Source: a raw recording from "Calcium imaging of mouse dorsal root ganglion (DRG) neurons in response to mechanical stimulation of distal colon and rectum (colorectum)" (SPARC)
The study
The authors image whole DRGs ex vivo, still connected to the colorectum, to characterise how colorectal sensory neurons respond to mechanical and chemical stimuli and where they lie in the ganglia. VGLUT2 sensory neurons express GCaMP6f (brighter when calcium rises).

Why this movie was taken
It is one of many recordings across ganglia, mice and stimuli, not chosen for what it shows. It films the L1 DRG of a male mouse (18.1 weeks, zymosan group; the record does not explain the treatment). The file name indicates mucosal shear, fluid flow along the colorectal lining; onset times are not recorded. Widefield, 175 frames over about 35 s (timing inferred from this mouse's other recordings), one frame kept in 12, so brief events can be missed. Scale unknown. Top: fluorescence as deposited, reduced in size. Bottom: same field, aligned, each spot's rise over baseline relative to its surroundings (black none, white 5%), lightly smoothed. It hides field-wide changes; focus shifts, movement or debris can light it up, and rings or crescents are probably dust. Only a small share of the neurons serve the colon.

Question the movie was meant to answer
Do any neurons in this ganglion change their calcium signal during mucosal shear, and if so which, when and how strongly?

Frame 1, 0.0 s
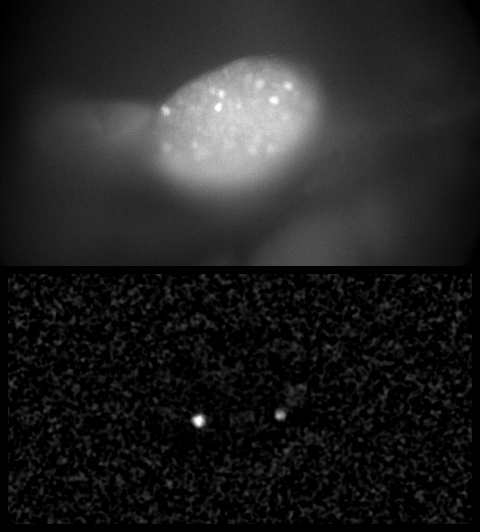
This L1 dorsal root ganglion houses the cell bodies of sensory neurons, each with one axon branch running to peripheral tissue and one to the spinal cord. Only a few serve the colorectum; most supply other tissues and should ignore a stimulus there. Flow along the mucosa should deform endings in the gut wall, open mechanosensitive channels and, if threshold is reached, send spikes toward the spinal cord. Spikes that invade the soma open voltage-gated calcium channels, and GCaMP6f reports the calcium entry, which typically outlasts the spikes by a second or so.

VGLUT2 neurons fill the ganglion as a glowing mass, with a nerve or root leaving at one end. A handful of somata stand out in raw fluorescence, yet most barely register in the change map, so their brightness probably reflects high reporter expression, steadily high calcium or sharp focus rather than a current response.

Two compact, soma-sized spots in the half of the ganglion away from those brightest cells are already above baseline, one near 5% or more and the other weaker. These are probably two neurons with raised calcium. Because shear onset is unknown, they could be firing spontaneously, already responding, or recovering from earlier activity; their time course should help separate these.

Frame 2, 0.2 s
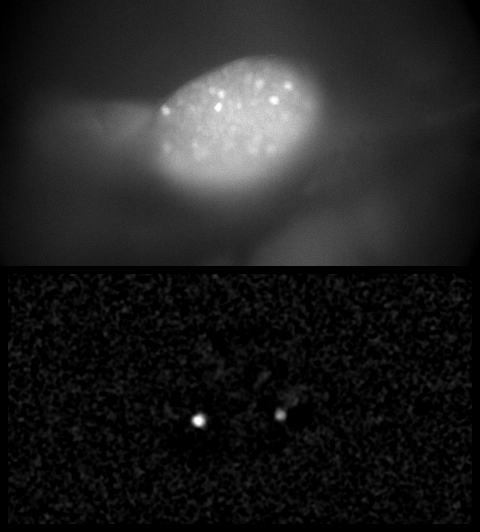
The two neurons keep their raised calcium over this 0.2 s, and no other soma joins them. The stronger cell still sits at the top of the 5% scale, so a small further rise or fall at its peak would not show. Its slightly fuller outline is too small a change to count as new calcium entry. The weaker cell is essentially unchanged.

Both signals recur in the same soma-sized places, which makes chance noise unlikely. The interval is too short to separate continued firing from the slow tail of an earlier burst, because a large soma clears calcium slowly and GCaMP6f adds its own lag. If firing has stopped, both cells should dim over the next second or so, whereas a lasting plateau would point to ongoing spikes or a steadily raised calcium level.

The faint, diffuse patches near the weaker cell lack a soma's compact shape and are not convincing responses.

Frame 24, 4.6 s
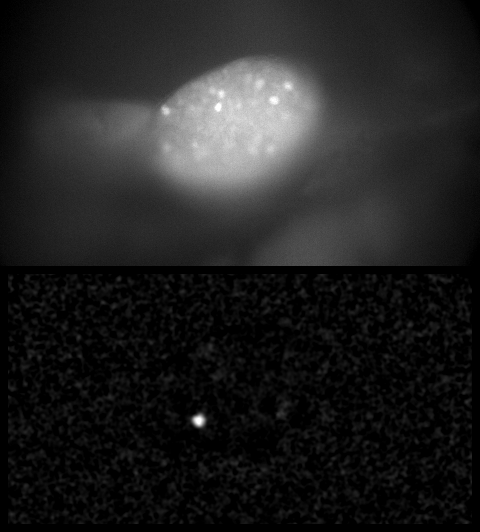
The weaker neuron is recovering: its calcium falls smoothly from about 3.5% to 2% by 2.4 s, passes half at roughly 3 s and is near 1%, about a third of its starting value, by 4.6 s, with no rebound. That course suits a cell that fired before filming and is now clearing calcium, probably through membrane and ER pumps. In DRG somata imaged in a similar gut-attached preparation, GCaMP6f usually returns to baseline within 1–2 s (PMC6513768). This slower fall therefore fits spikes thinning out, or a load large enough to engage mitochondria, better than the tail of a few spikes.

The stronger neuron stays at or above the 5% ceiling. Its raw fluorescence relative to its surroundings is nearly flat, so a large earlier load is not draining out of sight; continuing spikes or slow release from internal stores probably supply it. Its persistence argues against a ganglion-wide focus shift as the cause of its neighbour's dimming. No other soma shows a convincing rise, and the ganglion lies almost still, so nothing yet marks a stimulus.

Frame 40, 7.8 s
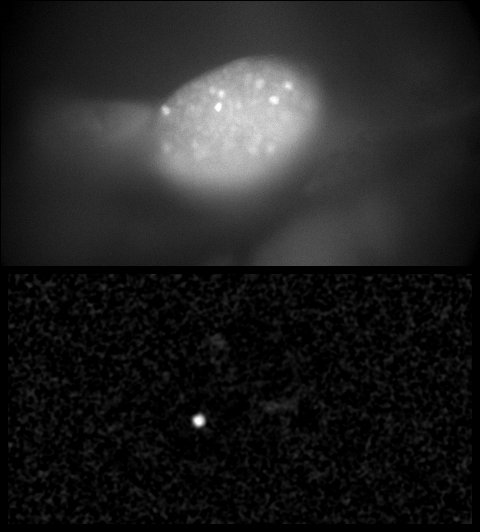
The ganglion starts to tremble at about 5.3 s after lying almost still, with small to-and-fro shifts of under a tenth of a soma's width that continue through 7.8 s. Flow through the gut, tugging on the ganglion through its attached nerve, is a likely cause: this ganglion's other two shear recordings begin trembling at the same moment. Shear therefore probably starts here, though nothing in the movie marks the flow itself. No soma begins a clear calcium rise in the next two and a half seconds.

The stronger neuron ignores this change. Its calcium was already at the 5% ceiling and its raw fluorescence stays flat, so its activity began before the probable flow and is not being modified by it. Continuing spikes that keep reopening voltage-gated calcium channels probably balance extrusion, although slow calcium release from mitochondria could also sustain a plateau.

The weaker neuron keeps fading, from about 1% almost to background, with no second response. Faint patches at the end of the interval are broad or elongated rather than soma-shaped and appear after the trembling starts, so they are more likely movement or focus change than recruitment.

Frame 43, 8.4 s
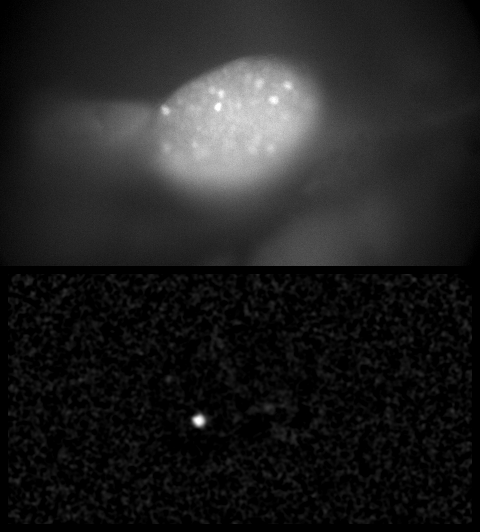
The stronger neuron keeps its calcium at or above the 5% ceiling through these 0.6 s, so whatever sustains its plateau is still at work, whether continued spiking or slow release from internal stores. Its outline becomes slightly uneven without growing or shrinking clearly, which is too little to count as new entry or recovery. The weaker neuron shows no second response.

One faint spot appears at 8.4 s, roughly over the bright soma beside the nerve exit. A few spikes there could let in a little calcium, but a bright cell also leaves a residue when the tissue shifts slightly, and one frame cannot decide; a real transient should brighten or decay smoothly over the next frames.

Movement or a focus change is plausible, because the patch near the ganglion's upper edge fades while the elongated one breaks up beside darkened areas. Neither change resembles a soma filling with or clearing calcium, so no further neuron is convincingly recruited.

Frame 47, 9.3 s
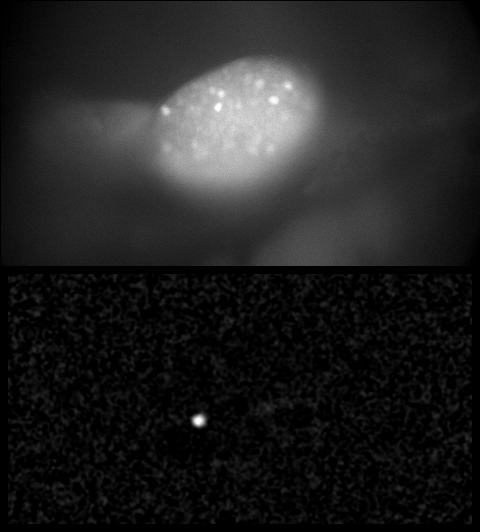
The stronger neuron is still holding its calcium at or above the 5% ceiling, now for more than nine seconds of filming, and its raw fluorescence is level too, so calcium supply and removal are close to balance. If spikes supply it, they probably arrive faster than a few per second: in similar DRG recordings single spikes stay separate up to about 4 Hz and fuse into a raised level by 8 Hz (PMC6513768), and no ripples are seen here, although frames five per second could miss some. Slow release from internal stores fits too.

The bright soma beside the nerve exit probably did not fire, because its faint signal is lost in the background by 8.6 s. Somatic transients in DRG neurons usually outlast that, so movement or noise explains it better.

Across the ganglion from the stronger neuron, a dim patch looks rounder from 8.6 to 9.1 s, then spreads and fades. It reaches only about 1% and borders darkened tissue while the ganglion is still trembling, so movement is likely, although a weakly active, deeper neuron cannot be excluded. No new response is convincing.

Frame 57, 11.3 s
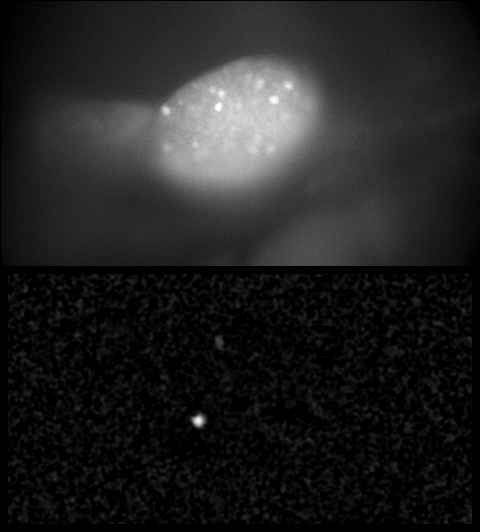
The stronger neuron begins to recover. Its raw fluorescence, level until about 9.4 s, starts to slide, and the part of its soma at the 5% ceiling shrinks until its peak is just below the ceiling by 11.3 s. Calcium removal is therefore starting to outpace supply, probably because firing is slowing. The change comes about four seconds after the ganglion began trembling, with no other soma falling alongside it, so nothing ties it to the probable start of flow.

A soma-sized, slightly elongated spot emerges near the ganglion's upper edge at 10.9 s and reaches a little over 1% by 11.3 s. A few spikes in a second neuron could do this, but a diffuse glow flickered at the same place from about 6 to 8 s, the sloping margin is close and the tissue is still trembling. A slight shift or focus change there is at least as likely; a continued rise and a smooth, seconds-long decay would favour a neuron.

The dim patch across the ganglion fades into the background by about 10.3 s without rounding up, which further weakens the case for a deeper active cell.

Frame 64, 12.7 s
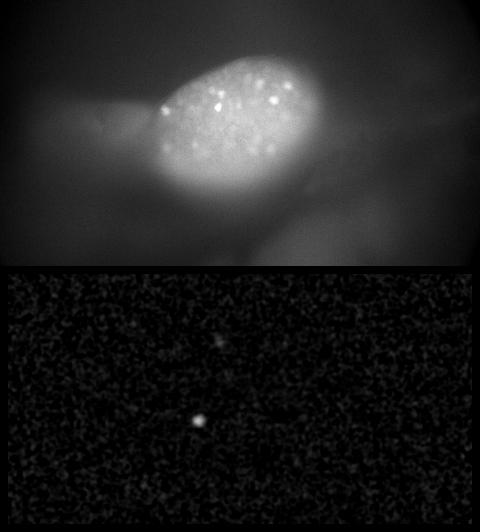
The stronger neuron is clearly recovering now, with calcium removal outpacing supply. Its signal slips from just below the 5% ceiling to about 3.6% by 12.7 s, while its soma stays in place and compact. Its raw fluorescence falls almost steadily, by about three quarters of a percent each second, which is slower than GCaMP6f alone would switch off after firing stopped (1–2 s in DRG somata; PMC6513768). Firing that tapers off, or slow release from internal stores running down, fits better than an abrupt stop.

The possible second neuron near the upper edge does not keep rising. Its signal persists near 1.5%, becomes slightly rounder around 12.1 s, then weakens and spreads by 12.7 s. Lasting nearly two seconds in one place makes random noise unlikely and could suit a brief, weak calcium entry, but its changing outline beside the ganglion's margin, in trembling tissue, leaves movement or focus the better explanation.

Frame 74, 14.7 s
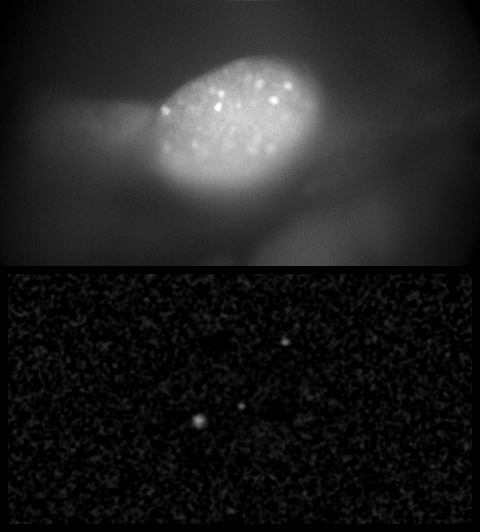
The stronger neuron keeps clearing calcium slowly: its signal eases from about 3.6% to just under 3% in two seconds, with no rebound. This is slower than the weaker neuron's early recovery, so pumps may be working against some remaining spikes or slow release from internal stores.

Two other places may now be taking in calcium. A small, compact spot beside the stronger neuron, toward the ganglion's middle, flickers near the noise from about 13 s and is clear by 14.7 s. Another, in the far upper part near some bright somata, gives a faint rise of under 1% around 13 s, sinks back, and reappears at 14.7 s. Both now reach only around 2%, as a few spikes might produce. Both emerge roughly eight to nine seconds after the ganglion began trembling. If that marks the start of flow, neither answers its onset promptly, although a delayed response is possible. Slight movement also continues, so they need to persist and decay smoothly.

The upper-edge spot is gone by about 13.3 s, and its site then turns darker than its surroundings, which suits movement or focus there better than a neuron clearing calcium.

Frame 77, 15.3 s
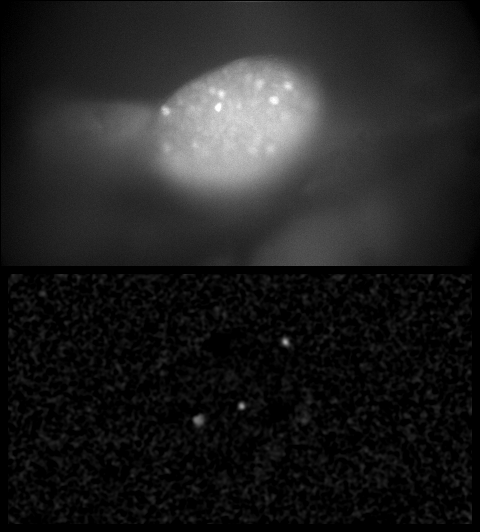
Two neurons are now probably taking in calcium together, while the stronger neuron keeps recovering. The soma toward the middle of the ganglion climbs from just under 2% to about 3%, and the one in the far upper part from a little over 2% to about 3.4%, both within 0.6 s and both staying compact and in place. Such a progressive rise suits repeated spikes whose calcium entry outpaces clearance, with GCaMP6f lagging slightly. The stronger neuron meanwhile eases to between 2 and 2.5%, so the three are not sharing one focus change. The brightest somata also leave no paired bright and dark residues, which makes movement a weaker explanation.

Both newcomers look smaller than the stronger neuron, so they may be smaller cells or more sharply focused. Rising together, they may be answering a common input such as shear, but two spontaneously active cells could coincide. The trembling that probably marks flow began about ten seconds earlier, so they are not answering its onset promptly. A faint, broad patch across the ganglion lacks a soma's shape.

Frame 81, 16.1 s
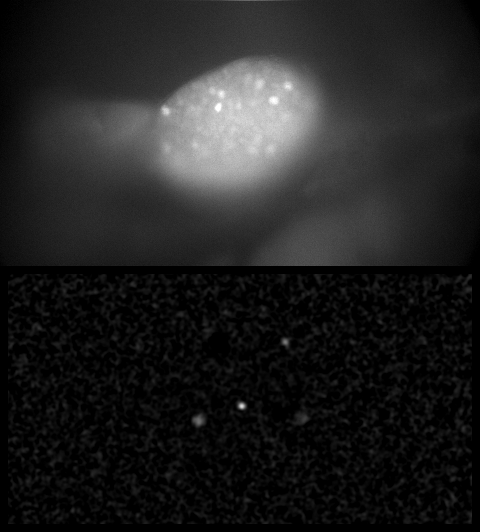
The two recently active neurons now part ways, one still gaining calcium while the other begins to recover. The soma toward the middle of the ganglion climbs from about 3% to just over 4%, staying compact, so spikes are probably still bringing calcium in faster than it is removed. The far upper soma fades gradually to about 2.4%, as expected if its firing stopped or slowed and pumps took over. Opposite changes at the same moment argue further against a shared focus shift. They do not rule out a common trigger, because a brief and a sustained discharge could follow the same shear, but the two cells are not firing in lockstep. The stronger neuron keeps clearing calcium slowly, to about 2%, without rebound.

The broad patch across the ganglion tightens by 16.1 s into a dim, roughly soma-sized spot below 2%. A deeper, blurred neuron starting to respond is possible, though the uneven outline, the darkened tissue beside it and the continuing tremble fit movement at least as well.

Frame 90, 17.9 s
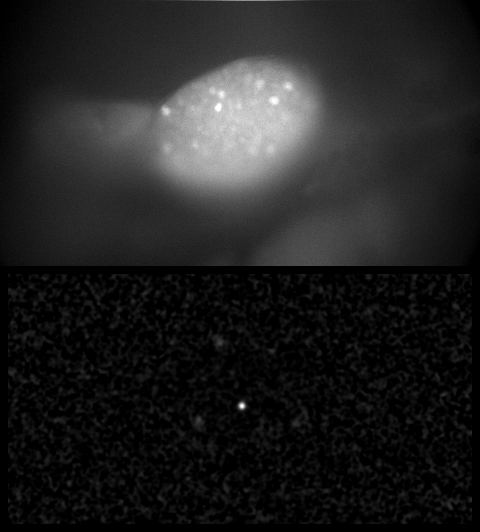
The neuron in the middle of the ganglion is now the main active cell: its calcium has climbed to the 5% ceiling and stays there through 17.9 s, its outline compact and slightly fuller. More than three seconds after it first appeared, it shows no recovery, so a sustained discharge is probably still supplying calcium.

The far upper neuron has finished recovering, merging with the background by about 17.3 s. Its smooth rise and fall over roughly two to three seconds suits a short burst. The first strong neuron keeps clearing calcium, falling to around 1.5%, with no second response to whatever excited the other two.

The patch across the ganglion spreads and fades after 16.9 s, just as the previously darkened upper-edge site brightens again. These sites also alternated earlier, so slow tissue tilt or movement, perhaps transmitted from the attached gut, is likelier than the deeper neuron I favoured at 16.1 s.

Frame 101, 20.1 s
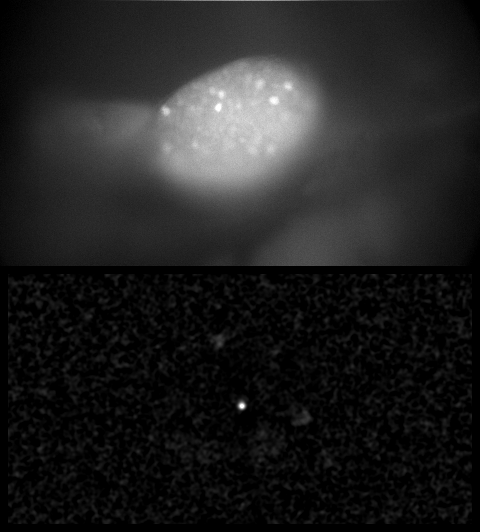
The middle neuron keeps its calcium at or above the 5% ceiling and is now the only strongly active soma. Its raw fluorescence still creeps upward until about 20 s, so about seven seconds after it emerged supply is only just coming into balance with removal. Sustained or repetitive spiking probably keeps its calcium channels supplying the soma, although slow release from internal stores could help.

The far upper neuron may fire again briefly: a faint signal of about 1% returns at its exact place around 18.5 to 19 s and is gone by about 20 s. A few spikes could produce it, and it is too weak and short to count as more than a possible second event. The first strong neuron has nearly finished recovering, with only about a tenth of its signal left at 20.1 s. It shows no second response, so whatever drives the middle cell is not re-exciting it.

The patch across the ganglion returns between 19.3 and 20.1 s, but becomes angular, while the upper-edge patch persists. They therefore do not simply alternate, as I suggested at 17.9 s. Both lie near the ganglion's margin, and broad haze appears elsewhere, so movement or focus change still fits better than recruitment.

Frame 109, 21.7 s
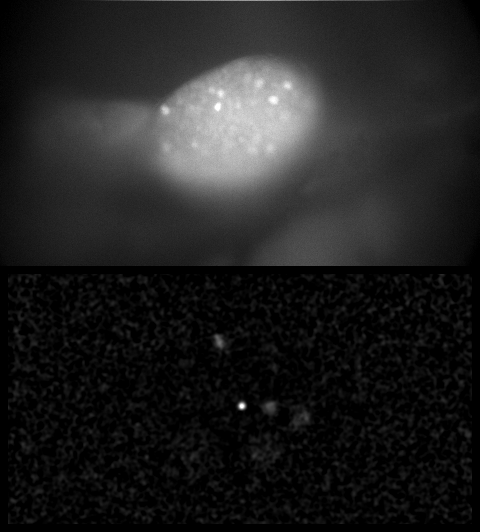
A weak signal returns between the middle neuron and the recurring patch across the ganglion. It is barely detectable at 20.7 s and grows to about 1.6% by 21.7 s, as a few spikes, or slower, sparse firing, might produce. It lies where a dim patch rounded up and faded around 8 to 10 s, so this is a second appearance at one site rather than a wholly new one. A deep, blurred neuron firing intermittently could do this. However, the signal is broad and soft-edged, lies against the upper flank of a visible soma, and both appearances fall while the ganglion is trembling, so movement or a local focus change fits at least as well. The upper-edge patch also brightens over the same second and stays elongated. A smooth decay that does not follow the edge patches would favour a neuron.

The middle neuron keeps its calcium at or above the 5% ceiling, about eight seconds after emerging. Its raw fluorescence is now level, so supply and removal are in balance. Ongoing spikes probably sustain it. The patch across the ganglion stays diffuse.

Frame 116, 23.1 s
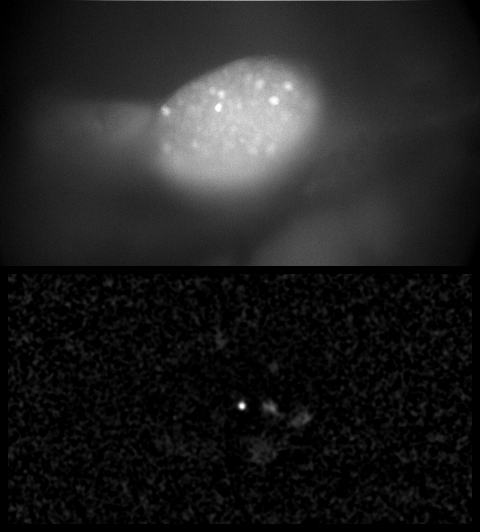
The middle neuron is still holding its calcium at or above the 5% ceiling, about ten seconds after it emerged. Its soma stays compact and its raw fluorescence level, with no sign that removal has overtaken supply, so ongoing spiking probably still sustains it, with slow release from internal stores as the alternative.

The weak signal beside it holds near 2% while the upper-edge patch fades almost to background by about 22.5 s, so the two do not share a time course. Its outline turns uneven and by 23.1 s stretches toward the recurring patch across the ganglion, which also elongates. The stretched end, still only about 1%, lies on the site of the neuron that was weakly raised at the start of filming and had fallen to baseline. That cell may be taking in calcium again, but in trembling tissue a local shift could draw the signal out in the same way, and so small a rise cannot decide.

A faint mark over one of the brightest somata and broad haze below fit slight tissue shift. Neither the first strong neuron nor the far upper one fires detectably again.

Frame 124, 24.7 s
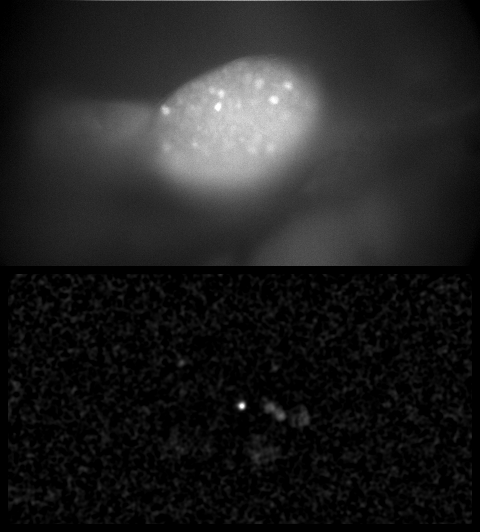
The neuron that was weakly raised at the start of filming is probably taking in calcium again. The uneven signal beside the middle cell resolves between 23.9 and 24.7 s into two adjoining, rounded, roughly soma-sized lobes of about 2%. The outer, newer one is centred exactly where that neuron lay at 0.0 s, and it rises from about 1% after some fifteen seconds near baseline. Spikes that outpace calcium removal could produce this. The ganglion has been trembling since about 5.3 s, so if flow began then, this neuron was active before it and rises again only late in it. The inner lobe, on the side of the middle cell, is less certain, and the patch beyond becomes broad and angular at the same time, so tissue shift may contribute.

The middle neuron stays compact at or above the 5% ceiling, over eleven seconds after emerging, so its calcium supply shows no sign of failing.

The upper-edge patch fades by about 23.9 s. A small, faint spot then builds from 24.1 s near the ganglion's margin, toward the nerve exit. It barely clears the noise, and with the sloping edge so close, it needs to persist before counting as a response.

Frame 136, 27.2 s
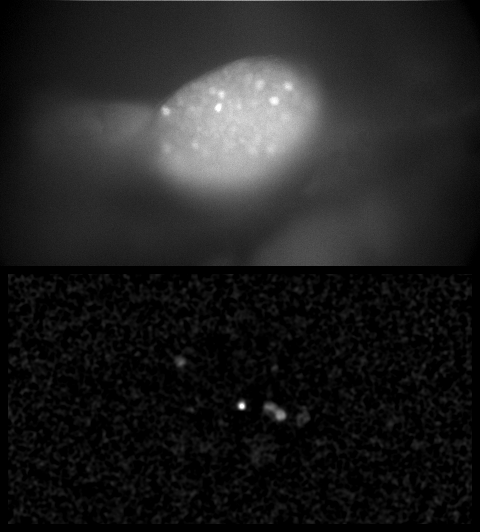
The initially weak neuron keeps gaining calcium: the outer of the two adjoining lobes, at its site, rises from about 2% to nearly 3%, mostly after 26.4 s, and becomes round and soma-sized while the patch beyond it hardly changes. That divergence weakens tissue shift as an explanation, and repeated spikes whose calcium entry outpaces the pumps could produce such a climb. The inner lobe stays weaker and curved, and the pair appears to bend around a faintly visible soma, so a small displacement of that cell could still be adding to it.

The spot near the margin builds until about 25.5 s, then persists at about 1.5–2%. This rules out passing noise and would suit weak, continuing calcium entry, but its outline keeps changing and the sloping edge is close, so it stays doubtful.

The middle neuron holds its calcium at or above the 5% ceiling, about fourteen seconds after emerging, so whatever supplies it, probably ongoing spiking, has not visibly waned.

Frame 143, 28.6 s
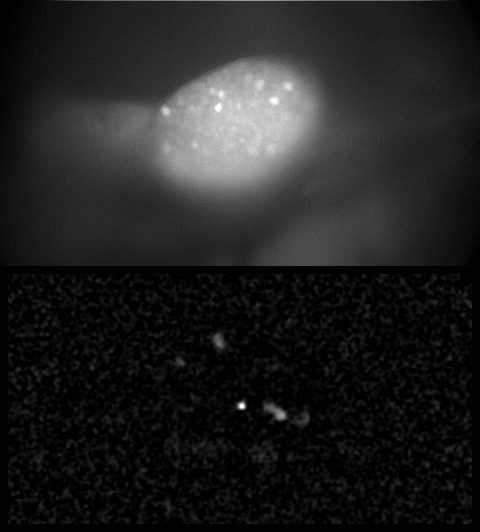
The ganglion stops trembling at about 27.4 s, after some 22 s of movement, so the flow that probably shook it has most likely ended. The middle neuron does not respond to this: its calcium stays level at the 5% ceiling for the rest of the interval. The initially weak neuron likewise holds near 3%. A response that depended on flow from moment to moment should begin to fall within the 1–2 s in which GCaMP6f recovers in DRG somata (PMC6513768), so both cells may be driven by something else or be discharging beyond the stimulus.

As the tissue settles, an elongated signal emerges at the recurring upper-edge site at 27.6 s, strengthens by 28.2 s to roughly 2%, then levels off. The doubtful spot farther along the margin, toward the nerve exit, weakens over the same second. Changes at two places on the sloping edge just as movement stops suit a small displacement better than one cell starting a burst while another clears calcium.

The outer lobe blends further with its weaker partner, and the patch beyond becomes a crescent, so local movement may still shape that group.

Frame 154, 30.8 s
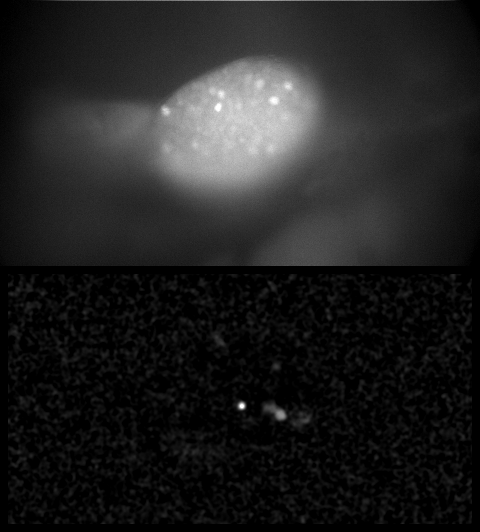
The initially weak neuron keeps its calcium raised in a ganglion that now lies almost still. Its lobe stays round and soma-sized at about 3% for these two seconds, while the upper-edge signal falls from over 2% to under 1% by 30.0 s. Steady calcium without tremble makes movement a poor explanation for this cell, and repetitive spikes could sustain the level. Its inner partner is dimmer and less compact, and the patch beyond stays ragged, so a slow shift may still contribute there.

The middle neuron remains compact at the 5% ceiling after about seventeen seconds. Neither cell falls in the three seconds or so after the trembling stopped, so neither appears to depend on flow from moment to moment, if that movement marks it.

The doubtful margin spot sinks close to background by about 30 s, along with the upper-edge signal, as fits an edge settling back. A faint spot of about 1% persists over one of the brightest somata in the far upper part. It lies on one side of that soma and has built very slowly, so a small residue of tissue drift explains it better than spikes.

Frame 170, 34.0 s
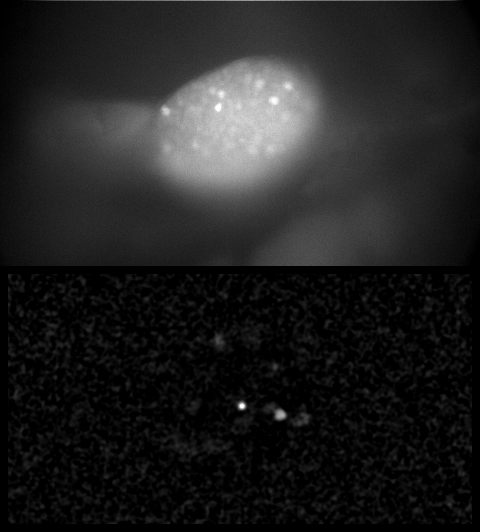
The initially weak neuron, beside the middle cell, gains a little more calcium, rising from just under 3% to about 3.5% by 32–34 s, while its inner partner sinks from 1.5% to about 1%. Their separation makes one displaced cell a weak explanation, and suits continued spiking in the outer soma while the partner, if a neuron at all, clears its calcium. The rise comes some five seconds after the trembling stopped, so it is unlikely to be driven by the flow itself. The outer cell's outline becomes slightly angular, and the patch beyond it still changes shape, so slow drift may contribute slightly.

The middle neuron remains at the 5% ceiling about twenty-one seconds after emerging, with its raw fluorescence level. Such persistence suits ongoing spikes better than the slow tail of one burst, as the first strong neuron fell to background over roughly twelve seconds once its decline began. It has now outlasted the probable end of flow by more than six seconds.

The upper-edge signal returns at 31.4 s, then weakens and persists irregularly, again more like tissue shift than a discharge. The faint mark over the bright far upper soma barely changes.

